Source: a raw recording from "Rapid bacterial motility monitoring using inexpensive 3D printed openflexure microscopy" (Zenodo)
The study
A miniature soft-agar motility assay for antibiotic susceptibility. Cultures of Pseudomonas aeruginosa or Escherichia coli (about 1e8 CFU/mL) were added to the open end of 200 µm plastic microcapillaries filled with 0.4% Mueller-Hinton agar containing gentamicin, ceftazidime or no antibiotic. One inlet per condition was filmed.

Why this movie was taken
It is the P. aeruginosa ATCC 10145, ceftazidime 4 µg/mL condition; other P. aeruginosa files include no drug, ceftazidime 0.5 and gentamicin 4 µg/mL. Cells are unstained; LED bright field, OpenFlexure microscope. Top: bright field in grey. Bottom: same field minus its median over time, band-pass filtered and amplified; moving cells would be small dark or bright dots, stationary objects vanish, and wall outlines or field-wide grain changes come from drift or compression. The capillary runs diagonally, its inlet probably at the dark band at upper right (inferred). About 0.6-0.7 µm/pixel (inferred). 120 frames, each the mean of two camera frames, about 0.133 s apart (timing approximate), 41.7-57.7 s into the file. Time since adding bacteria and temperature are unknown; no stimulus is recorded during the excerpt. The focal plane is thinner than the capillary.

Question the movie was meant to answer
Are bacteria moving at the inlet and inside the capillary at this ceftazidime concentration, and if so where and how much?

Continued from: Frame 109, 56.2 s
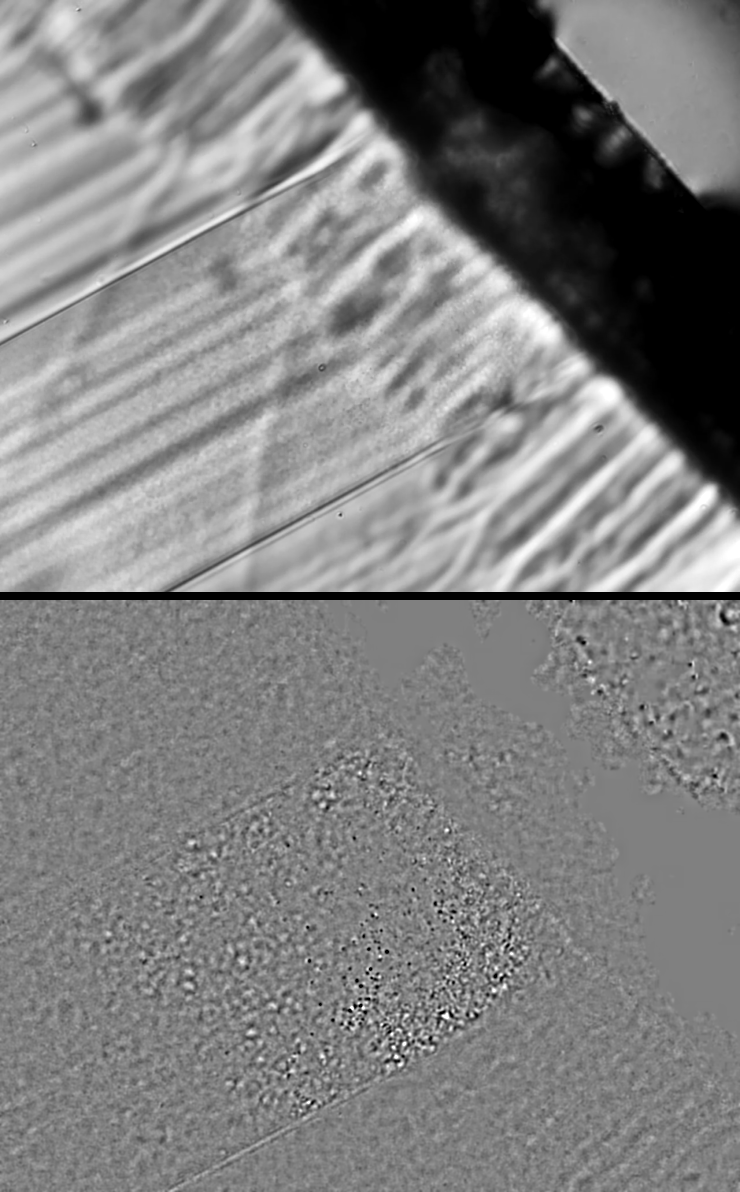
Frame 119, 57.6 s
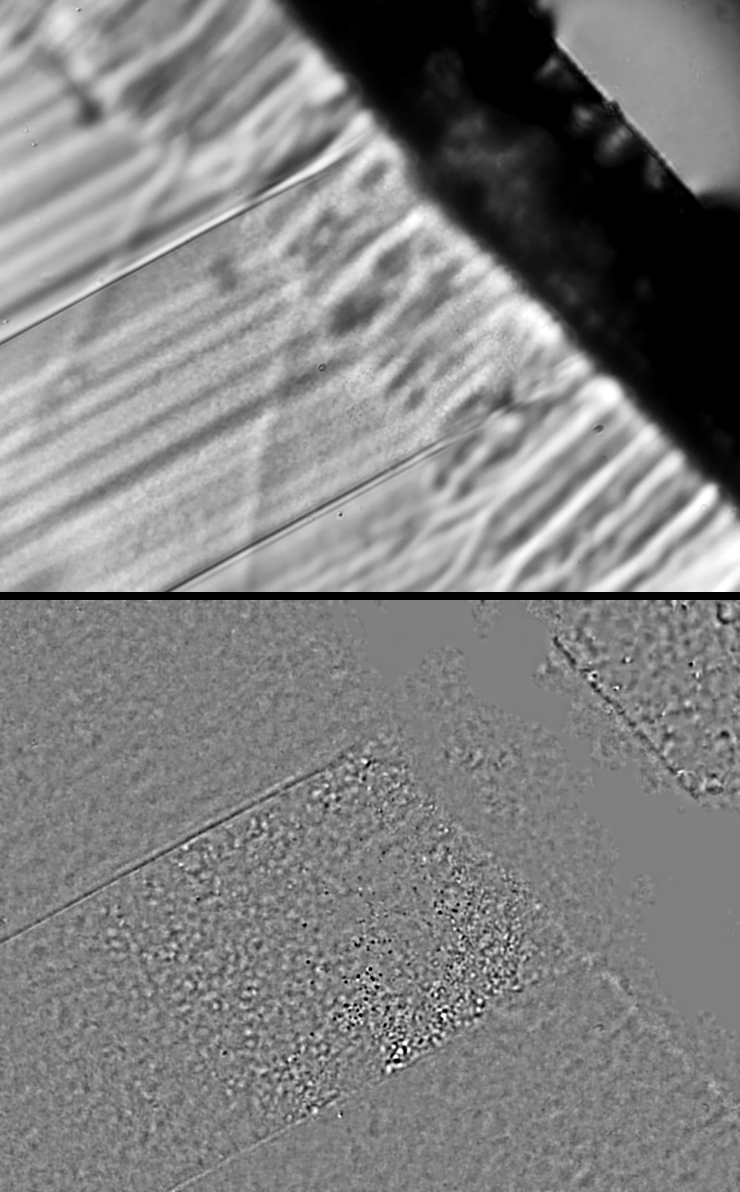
Most cells near the wall end the clip as they spent most of it, wandering with spacing changes of about a body length, and the population makes no net advance over these 1.4 s. One exception is a cell at the deeper fringe of the crowded zone. Still until about 56.8 s, it jumps away by at least 6 µm within 0.3 s, about 20 µm/s, and is lost among its neighbours. Thrust explains that better than diffusion, so some apparently still cells keep a working motor.

In the outside fluid, the ring-like body now hardly moves and a conspicuous cell nearby holds its place, so the slow drift suggested at 56.2 s was not sustained. The upper capillary wall and the dark band's edge strengthen together, so a stage or focus shift probably explains cells there fading.

Over these 16 s, bacteria occupy the agar to about one capillary width, and nearly all those that can be followed show Brownian-like motion, with a sparse minority making short runs. The cells' compact shape gives no sign of filamentation. With one inlet and an unknown exposure time, the scarcity of swimming cannot be attributed firmly to ceftazidime.

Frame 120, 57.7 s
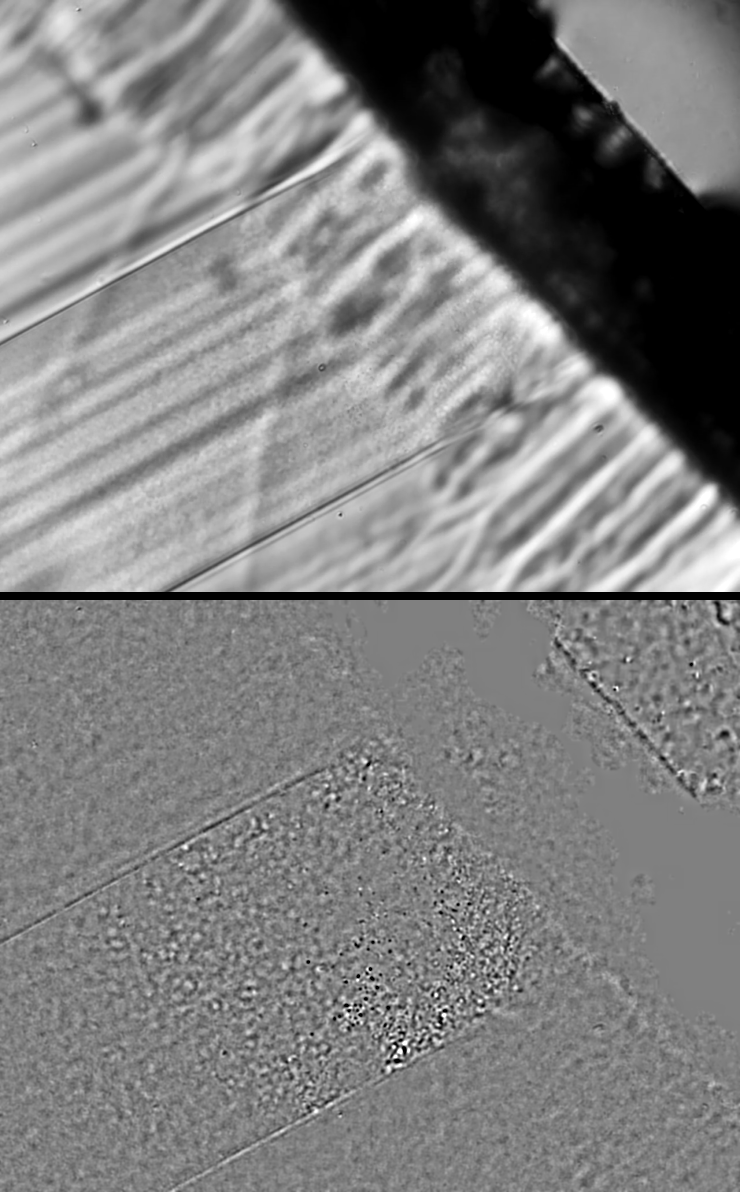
The cells in the group at the deeper edge of the crowded zone hold their places over this final 0.13 s, and the population does not advance. Almost every conspicuous cell there reappears in the same arrangement, within about half a micrometre, as diffusion predicts. A typical swimming *P. aeruginosa* would move several micrometres in this time, so these cells are not running. An isolated cell just deeper in the lumen dims without moving sideways, perhaps by tilting or leaving the focal plane, but the dark band's edge strengthens in the same step, so a small stage or focus shift may contribute.

In the outside fluid, the ring-like body and a bright spot by the band also stay put, giving no sign of flow. Because each frame averages two camera frames, a fast swimmer would be split or smeared into a fainter mark, so a motile minority among the crowded or defocused cells still cannot be excluded.

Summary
P. aeruginosa* swims with a single polar flagellum driven by ion flow across its membrane, and it usually crosses soft agar by runs, reversals and pauses in pores (PMC13188907). Ceftazidime blocks septum-building PBP3 rather than the motor, so a motility change would probably be indirect and slow. From 41.7 s, bacteria occupied the lumen to about one capillary width from the inlet, and this limit did not visibly advance by 57.7 s. Most cells that could be followed near one wall wandered about a micrometre per second without a shared direction, as diffusion of a free rod predicts. A sparse minority swam: one lumen cell ran about 16 µm at 24 µm/s and parked (51.0-51.8 s), and others probably darted from rest near 45.8, 47.1 and 56.8 s. In the outside fluid, cells ran at 14-30 µm/s (for example near 50, 51.7 and 52.3-53.1 s) among neighbours that held place. One cell or clump travelled about 60 µm at 6 µm/s until about 52 s, and a ring-like body drifted in from about 54 s and then stopped. Apparent gains and losses of cells often coincided with focus or stage shifts.

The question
Yes, bacteria are moving at both places, but inside the capillary few visibly swim. They occupy it from the inlet to about one capillary width deep (41.7, 48.2 and 57.7 s). Most motion there is small and sufficiently explained by diffusion (44.8, 49.6, 54.1, 57.7 s), with isolated short runs, best seen at 51.0-51.8 s, at the deeper fringe of the crowded zone and in mid-lumen. Swimming is easier to find in the outside fluid. The true fraction cannot be counted, because crowded, defocused or faster cells are easily missed. In the drug-free film over the same seconds, runs fill the lumen: about 4% of tracked movements exceed 6 µm in 0.9 s, against about 0.1% at the deeper edge of the crowded zone here. The gentamicin 4 µg/mL film gives about 2% and ceftazidime 0.5 µg/mL about 0.4%. This is consistent with reduced swimming under ceftazidime, but one inlet per condition, different focus and unknown exposure times prevent a firm attribution.

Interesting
First, the occupied zone ends at a steady limit, although its cells wander as if in fluid. Pores average about 0.7 µm in 0.2% agar (PMC13188907) and should be smaller at 0.4%, so the cells may fill a liquid pocket in front of firmer agar, or they may have swum in and then slowed. I am confident of the steady limit over 16 s, but not of its cause. Fluorescent beads of bacterial size and a time-lapse from loading would separate these.

Second, swimmers and still cells coexist, and some still cells suddenly run. Pauses, low motor energy from oxygen depletion, or a mixture of damaged and healthy cells could each explain this; the last two are guesses. Faster imaging of diluted cells, with a membrane-potential dye and re-aeration, would test them.

Third, the cells look compact, without evident filaments. Exposure may be short, growth slow, or the drug ineffective at this density. Confidence is moderate, because short filaments could escape notice. High-magnification cell lengths over hours, with and without the drug, plus an MIC at this inoculum, would distinguish these.

